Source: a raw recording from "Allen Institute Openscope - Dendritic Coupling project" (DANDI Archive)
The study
Awake, head-fixed mice, free to run on a wheel, see Gabor-patch sequences and natural movies whose habitual patterns are violated in later sessions. Two depths of a visual area are imaged together to ask whether coupling between apical dendrites and somata depends on how well input matches predictions.

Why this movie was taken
It is one recording of many, not chosen for what it shows, with no pattern violations. Male mouse 661749, 85 days old (Cux2-CreERT2;Camk2a-tTA;Ai93), posteromedial visual area; layer 2/3 pyramidal neurons express GCaMP6f (brighter when calcium rises with activity). Left: nominal 55 µm, aimed at apical dendrites (may include upper somata). Right: nominal 165 µm, aimed at cell bodies. Bright cells can ghost at the same spot in the other panel. Blank screen 0-9.8 s, then Gabor sequences ('rotate' block; four 0.3 s images, 0.3 s blank, every 1.5 s) to 50.1 s. Mean running speed is about 30-36 cm/s at 15-20 s, 3 cm/s in the 2.5 s either side, 20 cm/s from 45 s, otherwise about 0. Two-photon, 9.5 Hz, 3 raw frames averaged (about 0.31 s per frame); authors' motion correction and denoising; fixed contrast set separately per panel. Scale not recorded.

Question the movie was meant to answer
Does fluorescence change in either plane, where and when, and is any change related to the visual stimulus, running or the other plane?

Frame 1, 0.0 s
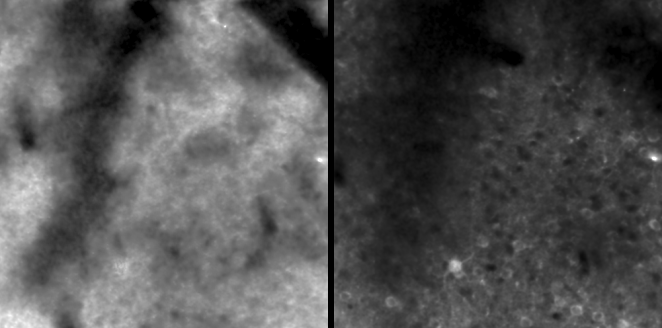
Layer 2/3 pyramidal neurons of the posteromedial visual area are being imaged at two levels. Their apical dendrites collect input near the surface, much of it feedback from other areas (known from other work), while the somata below integrate this with basal input and fire. GCaMP6f reports the calcium that enters with spikes or dendritic events, so the experiment asks whether the two compartments rise together when Gabor sequences arrive, and whether running alters this.

At this moment the screen is blank and the mouse is nearly still, so this is a baseline. In the deeper plane many somata appear as dim rings, because GCaMP6f fills the cytoplasm and is largely kept out of the nucleus. One soma is filled and bright, with thin processes leaving it; it may be active or may simply carry high or nuclear indicator, which one frame cannot decide. The shallow plane is a diffuse felt of unresolved neurites, crossed by blood vessels that hold no indicator and shade the tissue beneath, probably explaining the dim part of the deeper plane. A mottled patch above the bright soma, and the bright spot at the same edge of both planes, match in position, so they may be ghosts rather than coupled dendrites.

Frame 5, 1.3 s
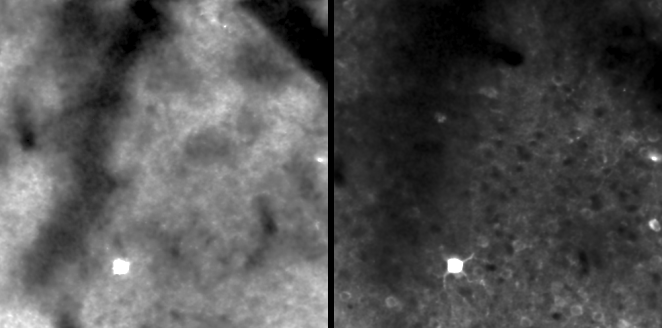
Individual layer 2/3 neurons are firing spontaneously: the screen is blank and the mouse is almost still, so neither Gabor input nor running explains these events. The bright soma begins to rise by 0.6 s and saturates the display by 0.9 s, still at 1.3 s. Its proximal dendrites brighten with it, probably because a burst of spikes back-propagates and opens voltage-gated calcium channels there. So this cell is alive and responsive, although its filled look at rest may still reflect nuclear indicator.

A ring-shaped soma at the deeper plane's edge brightens by 0.9 s, and another in the vessel-shaded region appears at 1.3 s. Most neighbours stay dim, so activity is sparse rather than a population wave.

The shallow plane flashes at the bright soma's exact position, at the same time and with a soma-sized blob far wider than an apical trunk. That is most likely a ghost, and is no evidence of coupling.

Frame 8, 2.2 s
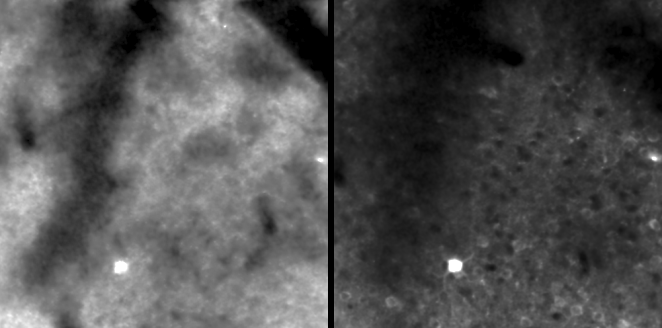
The three spontaneously active neurons are now clearing their calcium, and no clear new event replaces theirs. The soma in the vessel-shaded region fades through 1.6 s and is lost in the background by 1.9 s, while the soma at the deeper plane's edge falls back to a dim ring over about the same time. Decay over several hundred milliseconds fits pumps and exchangers removing calcium after a short burst, combined with GCaMP6f's own unbinding time.

The bright neuron's proximal dendrites lose roughly half of their signal between 1.3 and 1.6 s and then dim only slowly, yet its soma still saturates the display. A fast early loss fits thin dendrites, which usually clear calcium quickly because they have more membrane per volume. Saturation hides the soma's true time course, and the denoising spreads part of each event over neighbouring frames, so the two cannot be compared strictly. The matching shallow blob shrinks over the same time, which still fits a ghost.

The rest of the shallow neurites hold steady, so these somatic events had no visible widespread apical counterpart.

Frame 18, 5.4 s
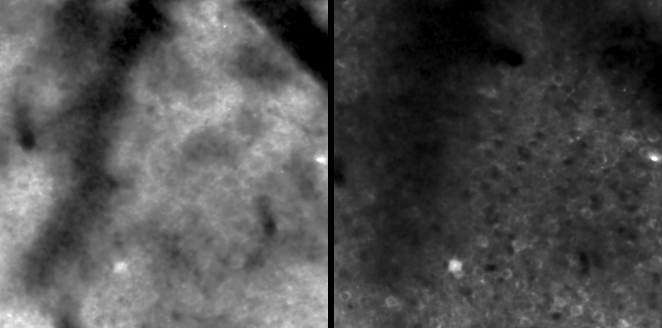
The bright layer 2/3 neuron fires again before it has finished clearing its first calcium load, then recovers. Its soma shrinks slightly within the saturated display by 3.2 s, swells again at 3.8 s, and then fades without interruption through 4.4 and 4.7 s, ending well below saturation at 5.4 s. The rebound probably reflects another short burst of spikes, smaller or at least briefer than the first, since its proximal dendrites hardly brighten. The screen is still blank and the mouse nearly still, so this too is spontaneous.

Now unsaturated, the soma still shows no dark nucleus, unlike its ring-shaped neighbours. That favours indicator inside the nucleus, which in other work goes with high expression and broader, slower transients [PMC9699699], so this cell may not be typical of the population.

A separate neuron or process toward the deeper plane's lower edge fires briefly: a hooked, partial ring flashes at 2.5 to 2.8 s and has gone by 3.2 s, as a few spikes would produce. No clear shallow match appears.

The shallow blob follows every rise and fall of the bright soma, as a ghost would. The surrounding apical neurites and most other somata show no clear, lasting change.

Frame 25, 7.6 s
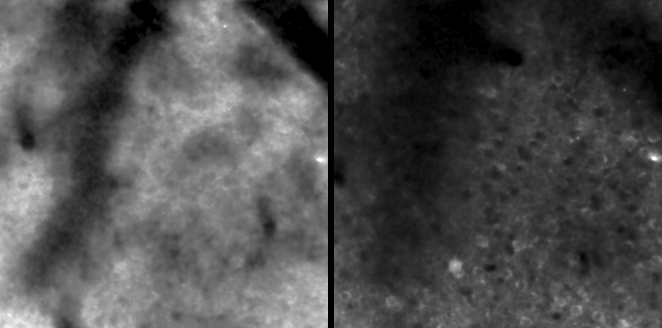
The layer 2/3 population stays quiet while the bright neuron finishes clearing its calcium. Its soma dims without interruption from 5.4 s and levels off by about 6.9 to 7.6 s, with no new rise, so it has probably stopped bursting. This tail looks slow for GCaMP6f, but the denoising carries part of an event into frames about three seconds either side, so much of the tail need not be calcium. The resting level is better evidence: the soma still outshines its neighbours and remains filled, which strengthens the case for high or nuclear expression.

The shallow blob fades with it and by 7.6 s has nearly merged into the surrounding neurites, again as a ghost would.

The bright structure at the edge of both planes brightens slightly in both at 5.4 to 5.7 s and then returns. Its saturated core hides the size, so this may be a small calcium event in one structure seen twice, or slight movement. No soma shows a lasting change, and the diffuse neuropil of both planes sinks by about 2 to 3%, through lower background activity or bleaching. That leaves a quiet baseline shortly before the first Gabor sequence.

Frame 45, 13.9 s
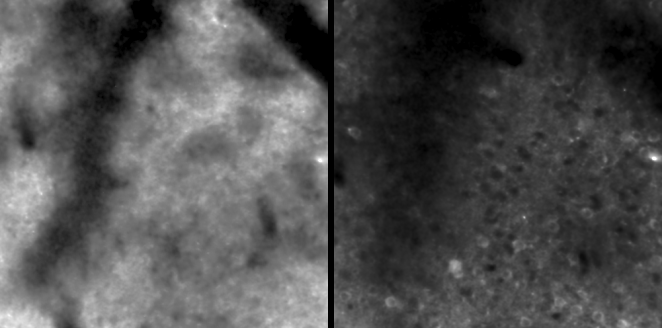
The first Gabor sequences, from 9.8 s, evoke no population response in layer 2/3: somata stay near baseline, and the diffuse signal of each plane changes by less than 1% over the first three seconds. Sparse coding, or weak responses, could explain this; in this mouse line single spikes are missed more often than not even at high magnification [PMC8060029].

One ring-shaped soma in the vessel-shaded region does brighten, faintly at 12.9 s and clearly at 13.9 s, probably from spiking. The denoising smears events backwards as well as forwards, so firing may have begun close to 13.9 s. Recorded running is just beginning around this time, so one event cannot separate vision, locomotion and spontaneous firing. This soma has no matching shallow blob. The previously bursting neuron sinks slightly further toward its plateau, so the stimulus does not visibly drive it.

The shallow neuropil brightens by about 3% from roughly 12.5 s, near the start of movement, and the deeper plane by less. Arousal-related input to apical dendrites could do this, but it is small and seen once. Faint rings and vessel edges waver, yet the fine pattern of both planes shows no lasting change, so nothing here requires a shift in depth.

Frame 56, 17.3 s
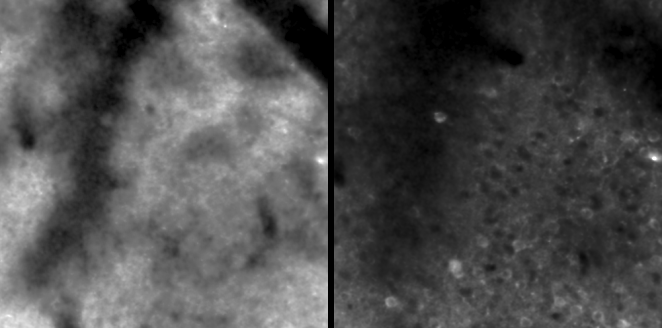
The layer 2/3 soma in the vessel-shaded region that fired on the blank screen at 1.3 s becomes active again, while the one seen at 13.9 s peaks at 14.2 s and returns almost to background by 17.3 s. The recurring soma is first faintly visible at about 15.8 s and rises most steeply at 16.7 to 17.0 s into a clear ring with a dark nucleus. A rise over several frames suggests repeated spiking, although the denoising can spread a sharp onset backwards.

It rises during fast running, late in a Gabor sequence, but its earlier event came at rest without any stimulus. Running is therefore not needed for this cell to fire, though it may favour it. In other work activity in this area falls with running speed on average while stimuli are shown, with individual cells going either way [PMC8967903]. The diffuse signal here fits that: between about 14.2 and 17.3 s it falls by roughly 4% in the shallow plane and 2 to 4% in the deeper one. Blood-volume change could contribute.

A faint blob appears at the matching shallow position, inside the dark vessel profile, where few labelled dendrites are expected. Ghosting is again the likeliest explanation.

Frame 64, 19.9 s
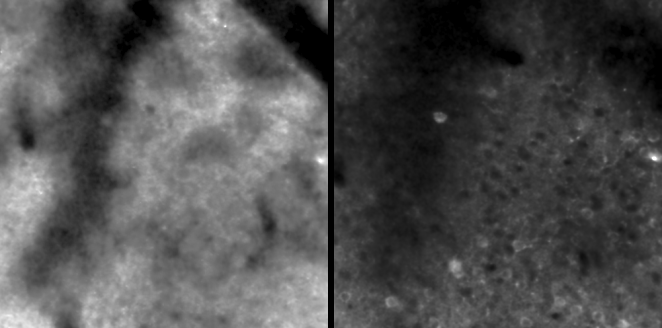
The recurring layer 2/3 soma in the vessel-shaded region keeps its calcium high through the rest of the fast run, about four seconds after it became visible. Its level is almost flat from 17.3 to 19.5 s, with no peak after each Gabor sequence, and starts to climb at 19.9 s. Continued firing under locomotion or arousal is the simplest reading and fits better than a response locked to each image. The denoising can also hold a signal up for about three seconds around a burst, so firing need not have been continuous. One cell during one run cannot establish the cause. Its faint shallow counterpart persists too, again like a ghost.

A ring-shaped soma near the deeper plane's edge dims modestly by 19.9 s, so activity is not rising in every cell; the previously bursting cell holds its level.

The diffuse signal of both planes is lowest near 17 to 18 s and recovers by about 3% by 19.9 s, toward the end of the run. This is small and spread over the neuropil, so it could be returning background activity or a change in blood volume.

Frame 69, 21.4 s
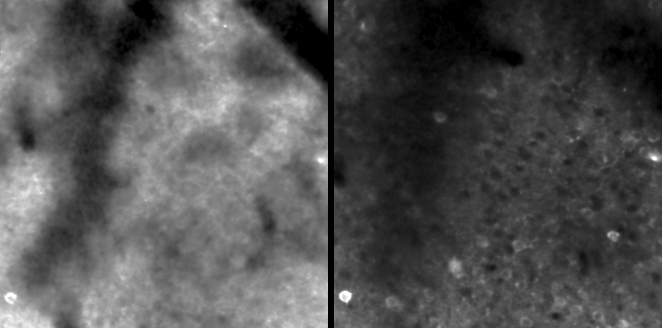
The layer 2/3 soma that stayed active through the fast run reaches its strongest signal at 20.2 s, as the mouse slows, and then clears its calcium to a dim ring by 21.4 s. This fits a last burst followed by the end of firing. The timing keeps locomotion or arousal plausible, but this cell also fired at rest.

Three other neurons now fire nearly together. A corner soma, a dim ring at 19.9 s, rises slightly at 20.8 s and jumps at 21.1 s to saturate by 21.4 s, probably through a strong burst. A small soma in the vessel-shaded region peaks at 21.1 s, and another toward the opposite edge goes from faint at 21.1 s to clear at 21.4 s. The diffuse signal of both planes rises by about 3 to 4% over the same second, so a shared input, perhaps linked to slowing or arousal, is possible. These rises fall within a Gabor sequence, but earlier sequences did not visibly drive these cells.

The corner soma's shallow counterpart is a ring with a dark nucleus, which makes it a ghost of the soma. Two small shallow spots are different: they flash at 20.5 and 21.1 s at places where nothing changes below, so they may be brief local calcium events in labelled neurites.

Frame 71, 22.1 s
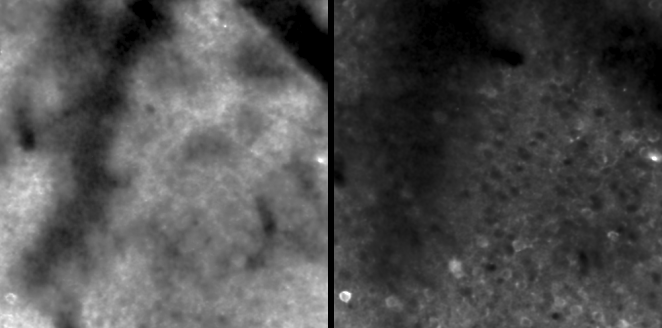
The layer 2/3 neurons that had just become active stop firing strongly and clear their calcium within about 0.7 s. The soma toward the edge opposite the corner cell stays bright through 21.8 s, then drops to a dim ring by 22.1 s. The small soma in the vessel-shaded region is almost gone by 21.8 s, and the run-active soma fades into the background by 22.1 s. Decay this fast fits GCaMP6f after a brief burst.

The corner soma still saturates much of its ring, so its own fall is partly hidden. Its unsaturated shallow ghost dims sharply between 21.8 and 22.1 s, indicating that its calcium is falling too.

By timing, a new Gabor sequence starts near 21.8 s, yet no cell clearly rises by 22.1 s, though this is early to judge. The diffuse apical signal falls by about 5% as these somata decay, and the deeper neuropil by about half as much. The burst was therefore part of a brief, shared rise, although a diffuse signal cannot say whose dendrites carried it.

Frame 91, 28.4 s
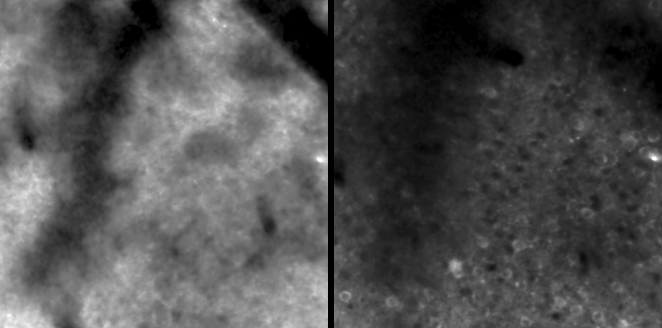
The layer 2/3 population settles back toward quiet as the mouse stands still, although Gabor sequences continue. The corner soma loses most of its calcium signal by 22.7 s and, after a shoulder, becomes a dim ring with a dark nucleus by about 25 s. Its larger burst left more calcium to remove, and the denoising also lengthens such tails. Slight rebounds near 26 and 27.4 s suggest a few further spikes. Its shallow counterpart fades in step, as a ghost would.

One soma in the vessel-shaded region jumps at 24.9 s, peaks at 25.2 s, is faint again at 26.2 s and lost by 27.4 s, suggesting a short burst. By timing, it rises just as a Gabor sequence begins near 24.8 s, but neighbouring sequences show no clear repeat, so chance remains possible. Running cannot explain it.

Several dim rings waver and a small shallow vessel profile loses contrast, but the fine pattern of both planes shows no lasting change. Local blood content or residual noise explains this better than a depth shift. The apical neuropil shows no clear rise, including with the 25.2 s burst.

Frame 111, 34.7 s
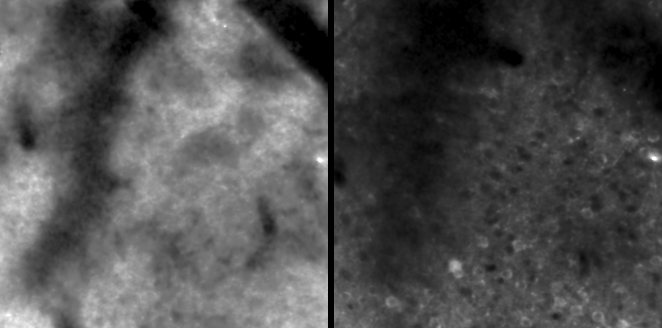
The layer 2/3 population stays quiet through about four more Gabor sequences while the mouse stands still. No soma shows a clear transient, and the diffuse signal of both planes stays within about 2 to 3%. Very weak events could be missed, but sustained or widespread recruitment by the stimulus is not visible.

The corner soma's ring fades gradually after 29.3 s and is hard to see by about 32.5 s. It thereby returns to about the level it had during the first run, before its burst, so this is the end of calcium clearance rather than the cell leaving view. Several other rings soften and thin processes look clearer over the same period, but the fine pattern of both planes does not change lastingly, so neither coordinated silencing nor tissue movement is needed.

The filled neuron holds its plateau, now more than 25 s after its last visible burst. This points further toward high or nuclear indicator rather than uncleared calcium.

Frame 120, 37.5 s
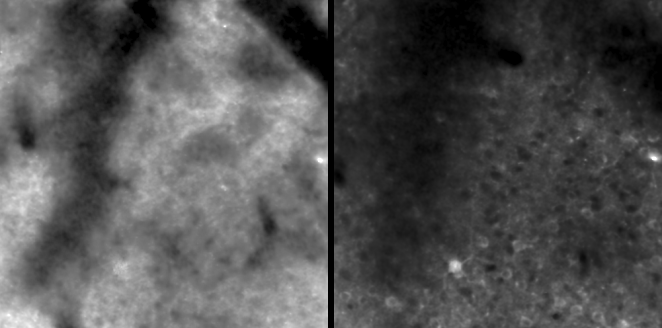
Two layer 2/3 neurons produce separate calcium events while the mouse stands still. The soma in the vessel-shaded region that was active during the first run reappears at 35.6 s, is clearest at 36.2 s and is almost lost by 37.2 s, which fits a short burst followed by clearance. Firing here at rest confirms that this cell does not need running. It starts about 0.3 s into a Gabor sequence, yet does not rise again visibly with the next one, from about 36.8 s, so a visual cause is unproven.

The filled neuron then brightens, slightly at 37.2 s and clearly at 37.5 s, with its proximal dendrites. Spiking with back-propagation is the likely cause, although the denoising can make a sharp rise look gradual. This cell therefore remains responsive despite its high plateau. The shallow patch above it brightens too, as a ghost would.

A short stretch of shallow neurite brightens from about 36.6 s and peaks at 37.5 s, with no change at the same place in the deeper plane. It may be a local dendritic calcium event, though its parent cell is unknown.

The diffuse signal of both planes also climbs, by about 4% between 35.3 and 37.5 s. Without running, a shared rise in background activity is the likeliest cause.

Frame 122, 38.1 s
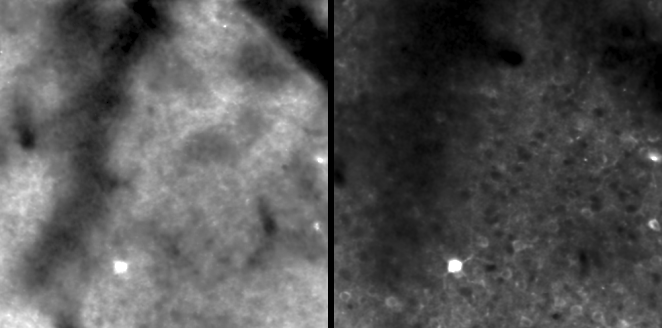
Two layer 2/3 somata are now firing strongly within about 0.3 s of each other while the mouse stands still. The filled neuron brightens further at 37.8 s, then jumps to saturation by 38.1 s, probably as scattered spikes give way to a burst. Its proximal dendrites brighten with it, but change far less. A ring-shaped soma at the deeper plane's edge brightens at 37.8 s and further at 38.1 s, keeping a dark nucleus. It is the same soma that fired with the filled neuron at 0.9 to 1.3 s, so this pairing has now occurred twice and shared input becomes more likely.

By timing, both rises come late in the sequence that began near 36.8 s. The first pairing came on a blank screen and earlier sequences did not drive either cell reliably, so vision is not needed.

Each soma gains a compact shallow counterpart at its own position, on the same schedule, most likely ghosts. The shallow neurite seen at 37.5 s has faded by 38.1 s, while another small shallow spot with no deep match appears. The diffuse signal of both planes rises further, to about 6% above its level at 35.3 s. The same pair's first burst brought only 1 to 2%, so scattered light from these cells is not enough to explain it, and a broader rise in activity is probable.

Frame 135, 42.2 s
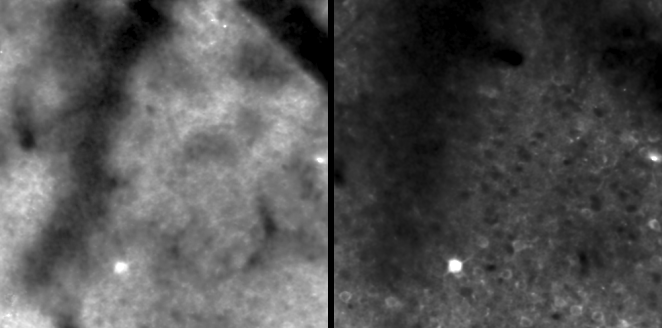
The filled layer 2/3 neuron keeps firing in bouts rather than ending with one burst. Its soma and proximal dendrites reach their strongest signal at 38.8 to 39.1 s; the dendrites drop by 39.4 s, while the soma fades to about 41.0 s. The soma partly recovers at 41.3 to 41.6 s and declines again by 42.2 s, which probably reflects a smaller second burst adding calcium before the first load has cleared. Saturation prevents measuring either size.

By timing, the first rise began late in one Gabor sequence, while the rebound begins at about the onset of the sequence starting near 41.3 s. The cell was falling at 40.3 s, early in the sequence between them, so firing is not consistently locked to image onset. The mouse is still, so running is not needed for either burst.

The soma at the deeper plane's edge peaks at 38.5 s and falls to a dim ring by about 39.1 s; it rises only slightly near 41.3 s, so the pairing is loose. A pinpoint near the deeper plane's lower edge flashes at 39.4 s, and the bright structure at the edge of both planes brightens slightly at 40.3 s. Both somatic counterparts in the shallow plane follow their somata, as ghosts would.

The diffuse signal stays high in both planes, reaching about 7 to 8% above its level at 35 s around 40 to 41.3 s. Widespread neurites are therefore more active than before, although no single dendrite can be tied to either soma.

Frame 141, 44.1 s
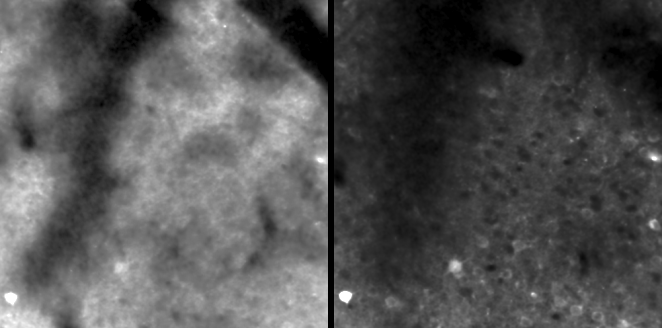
The corner soma that burst near 21.4 s fires a second strong, sustained burst as the filled neuron clears its calcium, so the two are driven independently. It is a dim ring until 42.6 s, brightens at 42.9 s with its nucleus still dark, and saturates from 43.2 to 44.1 s. Its nucleus then vanishes, more likely through saturation and blur than indicator entering it. Staying bright for about a second suggests repeated spiking, though saturation hides any early decay.

By timing, the rise follows a Gabor onset near 42.8 s, but preceding sequences left this cell dim, and its first burst came late in a sequence, so a visual cause is unproven. The mouse is still, whereas the first burst came as it stopped running.

The filled neuron falls below saturation by 43.2 s and its dendrites dim. Near the opposite edge, the small soma active at 38.1 s brightens modestly by 43.8 to 44.1 s, and a bright spot appears in the deeper plane at 44.1 s, too late to interpret.

The shallow counterpart of the corner soma shares its ring and timing, like a ghost. A small shallow spot that peaks at 43.2 s has no deep match and could be a local event in a neurite. The diffuse signal of both planes stays several percent above its level at 35 s, with no further lasting rise.

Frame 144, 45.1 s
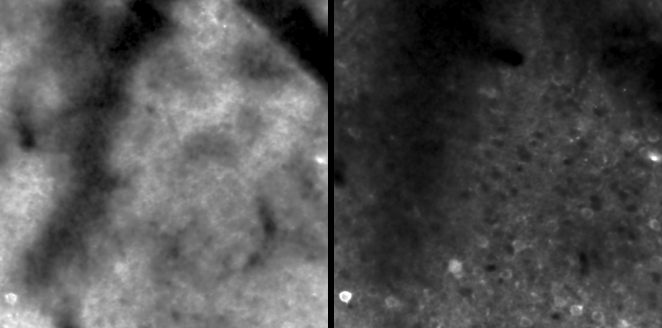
The corner layer 2/3 soma has probably stopped bursting and is clearing its calcium. It stays saturated through 44.4 s, begins to shrink at 44.8 s, and by 45.1 s is a bright ring with its dark nucleus visible again. This supports the earlier reading that saturation and blur hid the nucleus. Its shallow counterpart dims in step and becomes the same ring, as a ghost would. A new Gabor sequence, near 44.3 s by timing, does not visibly renew its firing.

Other cells change independently. The small soma near the opposite edge peaks at 44.1 s and falls to a dim ring, and the bright spot seen at 44.1 s fades by 44.8 s, so it was brief. A ring-shaped soma toward the lower edge brightens from 44.8 s and is clear by 45.1 s, probably from a short burst. Running begins at about this time, within the Gabor sequence, so locomotion, vision or chance could explain this late change.

The filled neuron dims slightly further. The diffuse signal of both planes eases by about 2 to 3% from 44.1 s, so it does not follow the lower soma's rise.

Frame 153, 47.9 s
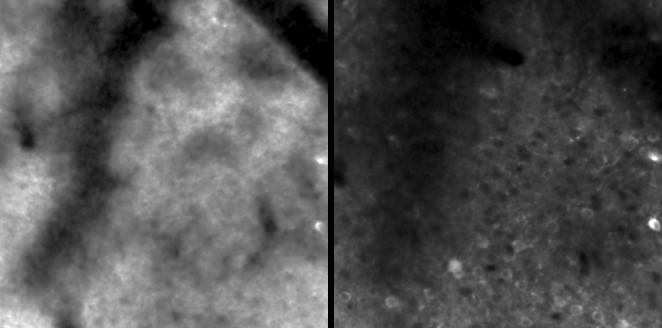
As the mouse runs, a group of layer 2/3 neurons becomes active almost together. Between 46.0 and 46.6 s four somata rise: the corner soma, which had fallen to a fairly dim ring by 46.0 s and now rebounds to about half its burst level; a soma at the lower edge, peaking at 46.3 s; the soma at the opposite edge, peaking modestly at 46.3 s; and the soma in the vessel-shaded region that was active at 13.9 s, peaking at 46.6 s. Each fades within about a second, probably after a short burst. The ring-shaped soma of 45.1 s had already dimmed by 45.4 s.

The edge soma then fires much harder, saturating at 47.6 s and still bright at 47.9 s. Another soma in the vessel-shaded region stays only faintly visible from 47.0 s.

The group rises about 0.2 to 0.8 s into the Gabor sequence starting near 45.8 s, and within about a second and a half of running onset; the edge soma's strong burst comes about 0.3 s into the next sequence. Running, vision and chance remain mixed, but a brief shared drive is plausible.

The edge soma's shallow counterpart brightens in step and shows a ring with a darker centre, like a soma and not a dendrite, so again a likely ghost. The filled neuron stays near its plateau, and the diffuse signal varies by only about 2 to 3%, so recruitment is limited to a few cells.

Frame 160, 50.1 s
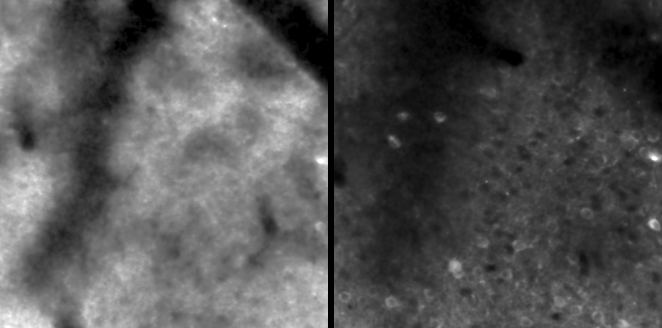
Three layer 2/3 somata close together in the vessel-shaded region become active one after another while the mouse runs. The first is faint at 49.2 s and a clear ring by 49.5 s; it is the cell that fired on the blank screen, in the first run and again at rest near 36.2 s. The second, faint since about 47.0 s, rises at 49.8 s and strengthens sharply at 50.1 s, when the third appears. A fourth shaded soma, higher up, brightens briefly and faintly at 49.5 s. These staggered rises probably reflect separate spike bursts, perhaps under a shared drive such as locomotion or arousal. By timing they fall about 0.4 to 1.3 s into one Gabor sequence, so vision and chance remain possible.

The edge soma does not simply clear its calcium. It dims by 48.2 to 48.5 s, bursts again at 48.9 s, at about the onset of that sequence, and falls to a bright ring by 50.1 s. Its shallow counterpart dips, rebounds and fades on the same schedule, as a ghost would.

A faint shallow spot inside the vessel profile matches the first shaded soma, again like a ghost. The filled neuron holds steady, while the diffuse signal of both planes rises by about 2 to 4% in the last two frames, as the shaded group fires. Over the whole movie somatic activity is sparse, comes in small clusters, and is not locked to the images, with no convincing coupling of a soma to its own dendrites.

